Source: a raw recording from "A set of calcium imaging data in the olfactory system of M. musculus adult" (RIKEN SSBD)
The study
In vivo two-photon GCaMP imaging at several levels of the adult mouse olfactory system, comparing activity during nasal airflow (natural breathing, artificial sniffing or continuous flow) and during odors at several dilutions.

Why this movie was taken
It is one recording of many, not chosen for what it shows. It films olfactory bulb glomeruli, with the signal inferred to come from mitral/tufted cell dendrites; the GCaMP variant is not recorded. The odor, benzaldehyde 1:2000, is read from the file label 'bz2000'. Artificial sniffing at one cycle per 0.6 s is inferred. Stimulus times are not recorded; onset at about 43 s is inferred from other trials, and the end is unknown. Both panels show the same 505 x 24 µm strip, 0.66 µm per displayed pixel. Top: gray fluorescence, lightly smoothed. Bottom: dF/F against the mean of 36-41 s, blurred by 4 µm: black no change, red +30%, yellow +80%, white +150% or more, blue -25%, cyan -50%. The 253 frames, 0.111 s apart (each the mean of 3 scans), cover 36.0-63.9 s of a 70 s recording. Motion and bleaching are uncorrected and detector offset is not subtracted, so movement or focus drift can also change dF/F.

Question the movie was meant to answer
Does calcium signal along the strip change around the inferred odor time or with the sniff cycle, and if so where, when and in which direction?

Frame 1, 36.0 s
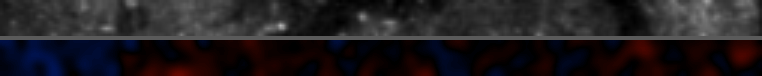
The strip crosses a row of olfactory bulb glomeruli, where axons of olfactory sensory neurons expressing the same receptor converge on the apical dendrite tufts of mitral and tufted cells. The GCaMP signal probably comes from these tufts, so hazy patches of neuropil a few tens of micrometres or more across are likely glomeruli. The dark gaps would be vessels or unlabelled tissue between them, and the small bright spots probably dendrites or cell bodies.

In other work, inhaled odor drives glutamate release from the sensory axons, depolarizing the tufts and letting calcium in, while periglomerular and short-axon cells can suppress them. Airflow alone can also drive some sensory neurons mechanically. Benzaldehyde, expected near 43 s, tests which glomeruli are excited or suppressed, and whether they follow the 0.6 s sniff.

The tufts are now in their pre-odor state, with no glomerulus strongly active. Calcium signal departs only modestly from the 36-41 s mean: the neuropil at the end farthest from the brightest patch sits below it, while its neighbour and scattered patches sit slightly above. That regional split could be ongoing or sniff-linked activity, but a small tissue shift would look similar, and one frame cannot separate them.

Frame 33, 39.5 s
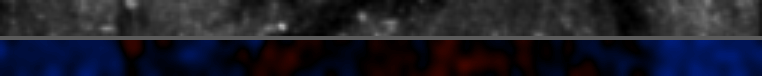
The tufts are still in their pre-odor state, but the two end glomeruli already carry a regular rhythm: their calcium rises and falls by about 7% around the 36-41 s mean once every 0.6 s, the inferred sniff cycle, without a sustained rise. Both end glomeruli move together with no measurable lag, so inhalation probably drives them through airflow-sensitive or residual odor input. In other work, airflow alone activated sensory axons in about half of all glomeruli, to different degrees (PMC13116878).

The rhythm is glomerulus-specific. The far end glomerulus's neighbour and the bright spots in the middle swing by only 1-2%, and the middle neuropil shows no detectable cycle. At 39.5 s both end glomeruli are in a trough, which therefore is a low sniff phase rather than lasting inhibition. Bright dendrites or cell bodies stay in place, which makes sideways tissue shift a poor explanation, though a breathing-linked focus change at both ends remains possible.

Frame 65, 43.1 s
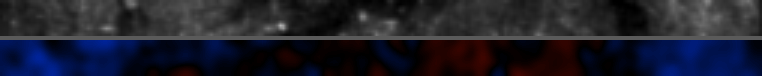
The tufts show no odor-evoked rise by the inferred onset at 43 s, while the sniff rhythm continues in both end glomeruli for six more cycles. Each cycle still lifts and lowers their calcium by about 6-7%, again together, so airflow-driven or residual odor input probably persists unchanged in strength. Beneath the rhythm, both slide slowly: by 42-43 s the brightest glomerulus averages about 5% below its 36-41 s mean and the far end glomerulus about 3% below. The lows seen at 43.1 s are the trough of a sniff on this slightly lowered baseline, not a lasting suppression.

The middle neuropil stays within about 3% of its mean, so uniform bleaching does not explain the slide; fading sensory drive or a small local focus change could. Its slight elevation near the brightest glomerulus at 43.1 s is too small to count as a response.

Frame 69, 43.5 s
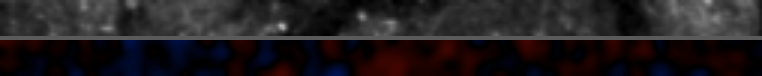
The two end glomeruli pass through one more sniff cycle, from trough near 43.1 s to peak at 43.4 s, before any clear odor response. The brightest glomerulus leads this time: its deficit shrinks at 43.2 s and it is about 6% above its mean at 43.3 s, while the far end glomerulus is still slightly low and becomes positive only at 43.4 s. In the preceding cycles the two rose together. By 43.5 s both are falling back, and the middle neuropil changes little.

Probably inhalation again drives their sensory axons by airflow or residual odor. The one-frame lead, and a peak a few percent higher than those of the previous few cycles in the brightest glomerulus, would fit a weak first contribution of benzaldehyde there, but one cycle cannot establish it. Bright structures stay in place, though breathing-linked focus change remains an alternative.

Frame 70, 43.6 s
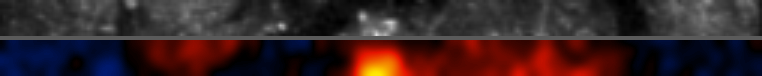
Mitral/tufted dendrites in the middle of the strip now begin a strong, localized excitation, the first change large enough to be a likely benzaldehyde response. In about one frame, a patch some 30 µm wide around a cluster of bright spots goes from slightly above its mean to roughly +40% overall and +80% at its centre. It is probably part of a glomerulus cut by the strip's edge, whose sensory axons respond strongly to the odor and release glutamate, letting calcium into the tufts.

The neuropil between it and the brightest glomerulus rises more modestly, up to the dark gap, as does part of the far glomerulus's neighbour, by about 10-15%: either weaker input or the first moments of their own rise. Both end glomeruli slip back below their means: probably their sniff trough again, though inhibition from the newly active glomeruli is possible.

The bright spots intensify in place while the ends dim, which argues against a uniform focus shift. Tissue moving in at the strip's edge is not excluded, so persistence or repetition with the sniff must confirm the response.

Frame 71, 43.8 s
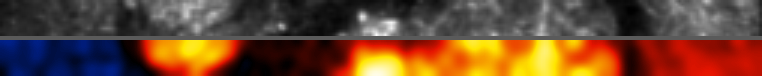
Odor-driven excitation, most likely from benzaldehyde, now spreads to several glomeruli, each keeping its own strength. The middle patch climbs to more than +140% near its centre. The far glomerulus's neighbour, about 60 µm wide, jumps to roughly +60%, and to +90% at its brightest, with a sharp outline, as expected if one receptor-specific input fills its tuft. The neuropil between the middle patch and the brightest glomerulus reaches about +40 to +100% and stops at the dark gap.

The brightest glomerulus swings from below its mean to about +25%, more than its previous sniff peaks, so lasting inhibition there is unlikely. It may combine the next inhalation's airflow input with odor. The far end glomerulus stays low, through a later sniff phase or perhaps local inhibition.

Bright dendrites intensify in place, and the tissue between the active regions barely changes, so a common focus shift is a poor explanation.

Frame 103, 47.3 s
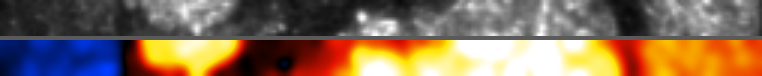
The tufts now hold a strong excitation through about six sniffs, a sustained, glomerulus-specific response, probably to benzaldehyde. Calcium builds over two inhalations to a peak near 44.5 s: the far glomerulus's neighbour reaches about +135%, much of the middle neuropil the scale's ceiling, and the brightest glomerulus about +115%. It then relaxes unequally. By 47 s the neighbour averages about +95% over a sniff and the brightest glomerulus about +70%, while the middle stays near the ceiling, which may hide decline. Sensory adaptation or presynaptic inhibition could cause this; in other work, habituated glomerular responses reflected weaker sensory input (PMC4585128).

Each inhalation rides on this plateau, moving the active glomeruli by some 10-17% around their average, with the patch and neighbour peaking slightly before the brightest glomerulus. Odor thus joins the sniff rhythm rather than replacing it.

The far end glomerulus is suppressed instead: its average falls to about −15% by 45.5 s and its sniff swing halves to about 3%. Lateral inhibition could do this, but in other work suppressed mitral/tufted calcium usually came with reduced glutamate input (PMC8059884), so weaker sensory release is as likely.

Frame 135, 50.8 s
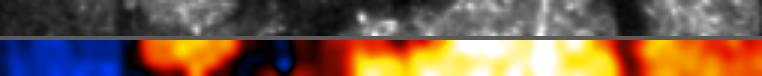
The tufts stay excited and sniff-driven, but adaptation is now strongly glomerulus-specific. Averaged over each sniff, the far glomerulus's neighbour loses the most: its calcium falls from about +95% to +60%, mainly after 48 s, within a fixed outline. The patch around the bright spots drops from about +105% to +75%, while the core of the middle neuropil stays near the scale's ceiling. The brightest glomerulus has stopped declining: it swings between about +55% and +90% every sniff around a steady +70%, so bleaching or a common focus drift cannot readily explain these different courses. Probably sensory adaptation and presynaptic inhibition of the axons act at different strengths on each receptor input; whether odor is still flowing is unknown.

The far end glomerulus stays near −15% with only a small sniff swing, so its drive remains reduced, by maintained inhibition or by weaker sensory release. A spot the size of a small cell body, between the neighbour and the middle patch, sinks to about −10%: perhaps a suppressed cell, but the tissue there has shifted by about half a micrometre, so slight displacement is at least as likely.

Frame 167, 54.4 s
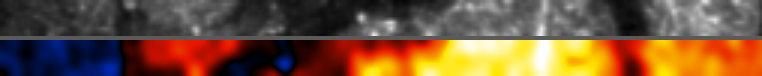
The tufts keep their odor-driven excitation but relax further, and the far end glomerulus begins to escape its suppression. Averaged over each sniff, its deficit shrinks from about −14% to −6%, mostly by 53.5 s, and its sniff swing grows from about 3% to 5% either side, so the recovery is real rather than a change of sniff phase. Over the same time its neighbour falls from about +60% to +40% within the same outline. The opposite trends fit waning lateral inhibition as the neighbour's sensory drive adapts, but they do not prove that the two are linked; the end glomerulus's own airflow-driven input could be returning.

Calcium in the middle core now drops off the scale's ceiling in places, revealing a slow decline that saturation may have hidden. The brightest glomerulus keeps swinging between about +55% and +90% around a steady average near +75%, so its input adapts least now. No glomerulus collapses abruptly, so the movie shows no clear odor offset. The small dim spot between the neighbour and the middle patch persists.

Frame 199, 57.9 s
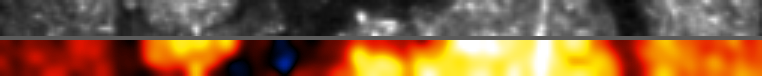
The input to the tufts changes abruptly near 55.8 s, and the odor drive probably stops there. Within about one sniff the brightest glomerulus loses most of its swing, from about 13% to 4% either side, and settles from about +70% to +50-55%. The far end glomerulus jumps from −12% at 55.7 s to +9% at 56.0 s and averages about +15% by 57.9 s, with its sniff swing restored. Its neighbour sinks to +13% at 55.9 s, then re-excites to nearly +60% by 56.8 s; the patch around the bright spots regains about +90% and the middle core changes little.

The far end glomerulus keeps its beat, but the neighbour, patch and core now peak about 0.2 s earlier in the cycle. Sniff timing is therefore unchanged while what each sniff delivers is not. In an airflow-increase trial of the same strip, the responses also start to fall near 56 s, supporting a stimulus end here, although none is recorded. Odor lingering in the nose could sustain the excitation, and rebound or relief of shared inhibition could explain the re-excitation. Outlines stay fixed, so a simple focus shift fits poorly.

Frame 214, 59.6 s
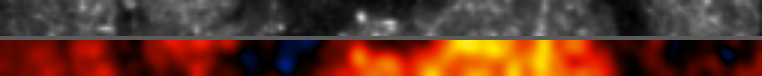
The excited tufts now decline together for the first time, though at different rates. Sniff-averaged calcium in the brightest glomerulus, the steadiest responder during the plateau, falls from about +50% to its pre-odor mean, mostly after 58.1 s. The neighbour drops from about +50% to +20%, the patch from about +80% to +55%, and the middle core leaves the ceiling for roughly +60%. Odor lingering in the nose after an earlier offset would fit, since in other work small responses just after an odor probably reflected incomplete clearance (PMC6597857); so would the fading of a rebound. A stimulus that ends only now cannot be ruled out. Sensory axons that bind benzaldehyde tightly might be silenced last.

The far end glomerulus does not share the fall. It averages about +13% and swings by some 6% either side every 0.6 s, so its input still follows the sniff and its suppression stays lifted. The neighbour, patch and core peak about 0.2 s after it in each cycle, close to its troughs. These opposing courses and fixed structures argue against a common focus shift.

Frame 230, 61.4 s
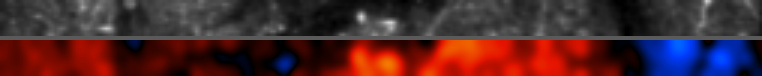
The tufts continue to relax, while sniff-locked input shows clearly on top of the decay. The far end glomerulus swings between about +2-8% and +20% each 0.6 s, and its neighbour, the bright-spot patch and the middle core peak about 0.25 s later, when it is low. This opposition repeats over three cycles. Different sensory latencies, local inhibition or odor leaving the nose at another phase of the sniff could set it.

The brightest glomerulus does not stop at its pre-odor mean: it falls below it by 59.8 s and averages about −18% by 61.4 s, with parts of its neuropil near −30%, deeper than its earlier troughs, and its sniff swing disappears. Lasting inhibition, hyperpolarization after the response or loss of airflow drive could explain this. A dendrite faintly visible there before odor stands out sharply in place as the surrounding neuropil dims. The same dendrite emerges as this glomerulus dims in an airflow-increase trial of the same strip, so chance focus drift is less likely, and with other regions still elevated uniform bleaching fits poorly.

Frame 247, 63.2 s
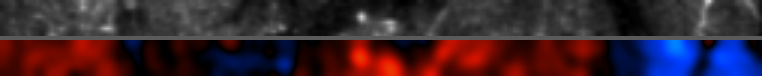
The tufts keep relaxing, and inhalation still drives them in nearly opposite phases for three more cycles. The far end glomerulus peaks near +15% in each sniff and falls almost to its mean between, while its neighbour and the bright-spot patch peak about 0.25 s later, during its lows. The brightest part of the patch loses height from about +80% to +65% at its peaks, and the middle core averages about +30% at first and +15% at the end. This decay over seconds is slower than GCaMP typically needs to clear, so residual odor, or receptors releasing it slowly, probably sustains the drive. The neighbour is now near its pre-odor mean, and the dim spot beside it broadens into a weak deficit across the adjoining neuropil.

The brightest glomerulus averages about −20%, and −30% in its darkest neuropil, with no measurable sniff swing, so it has probably lost sniff-locked input or remains inhibited. Its dendrite holds near its own mean while the surrounding neuropil is dim. Tissue position there is back where it was before odor, which weakens a focus change but does not exclude one.

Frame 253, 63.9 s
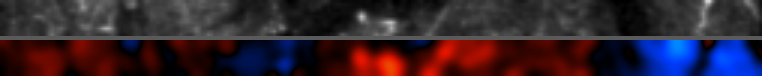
Inhalation still drives the tufts through one more cycle in near-opposite phases. The far end glomerulus falls from about +15% to near its mean by 63.5 s, stays low at 63.6 s and recovers to roughly +10% by 63.8 s. Its neighbour and the bright-spot patch do the reverse: the brightest part of the patch peaks near +65% at 63.5 s, dips to about +35% at 63.8 s and is turning up again by 63.9 s. The middle core broadly follows the patch. Different sensory latencies, or inhibition of the end glomerulus by its active neighbours, could produce this; a breathing-linked focus tilt could contribute.

The brightest glomerulus stays near −20% throughout, with no clear swing. It has probably lost most sniff-locked drive or remains inhibited, though a lasting local focus change is still possible. The patch and core have not returned to baseline when the recording ends, so their full recovery is not shown.

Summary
In each glomerulus, sensory axons carrying one receptor type excite mitral/tufted dendrites, while local interneurons can suppress them; GCaMP probably reports the dendrites' calcium. Before odor, both end glomeruli rose and fell together by about 7% every 0.6 s, suggesting airflow-driven or residual odor input. From 43.6 s, a middle patch, then the adjoining middle core, the far end glomerulus's neighbour and the brightest glomerulus were excited, peaking near 44.5 s at about +115% to the scale's ceiling, with the sniff rhythm riding on top. The far end glomerulus instead fell to about −15% and its swing halved. Excitation then relaxed unequally: the neighbour and patch declined most, while the brightest glomerulus held near +70-75% on average. Near 55.8 s the far end glomerulus jumped above baseline, the brightest lost most of its swing, and the neighbour and patch shifted phase and re-excited, probably because the odor stopped. After 58.1 s the responders declined together. By 63.9 s the patch and core remained elevated, and the brightest glomerulus lay near −20%.

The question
The movie answers yes to both parts. Around the inferred odor time, calcium rises from 43.6-43.8 s in the middle patch and core, the far end glomerulus's neighbour and the brightest glomerulus, and stays high for at least 12 s; the far end glomerulus falls. Different directions within fixed outlines argue against a common focus shift, but one trial with inferred timing cannot prove that benzaldehyde is the cause. In an airflow-increase trial of the same strip the middle core barely responds and the far end glomerulus rises, so the pattern here is not explained by added airflow. A 0.6 s rhythm is present throughout in the far end glomerulus, until about 60 s in the brightest, and mainly after odor onset in the neighbour, patch and core. No sniff record confirms its phase, and breathing-linked movement could contribute.

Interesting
1. The far end glomerulus follows airflow before odor, is suppressed during it, and steps above baseline near 55.8 s. Lateral inhibition followed by release could explain this, but so could weaker and then restored sensory release; in other work suppressed mitral/tufted calcium usually accompanied reduced glutamate input (PMC8059884). High confidence in the time course, low in the mechanism. Repeat with recorded valve times and glutamate imaging, then silence short-axon or periglomerular cells.

2. During odor the neighbour, patch and core peak about 0.2 s before the far end glomerulus; after 55.8 s they peak about 0.2 s earlier again, close to its troughs, while its own timing does not move. Odor lingering in the nose and reaching the receptors at another phase, or rebound, could cause this. The shift is fairly secure, its origin less so. Image faster with a sniff record and a calcium-insensitive reference label, and compare sniffing with continuous flow.

3. The brightest glomerulus falls to about −20% after excitation and loses its sniff swing, while a dendrite there stands out. It dims similarly, and the same dendrite emerges, after an airflow increase in another trial, so a lasting after-effect of strong drive is plausible, with moderate confidence. The dendrite's contrast over the neuropil about doubles, so simple unmasking may not be the whole story and stimulus-linked focus change is not excluded. Volumetric imaging with the reference label, plus axonal glutamate or calcium imaging, would separate these.

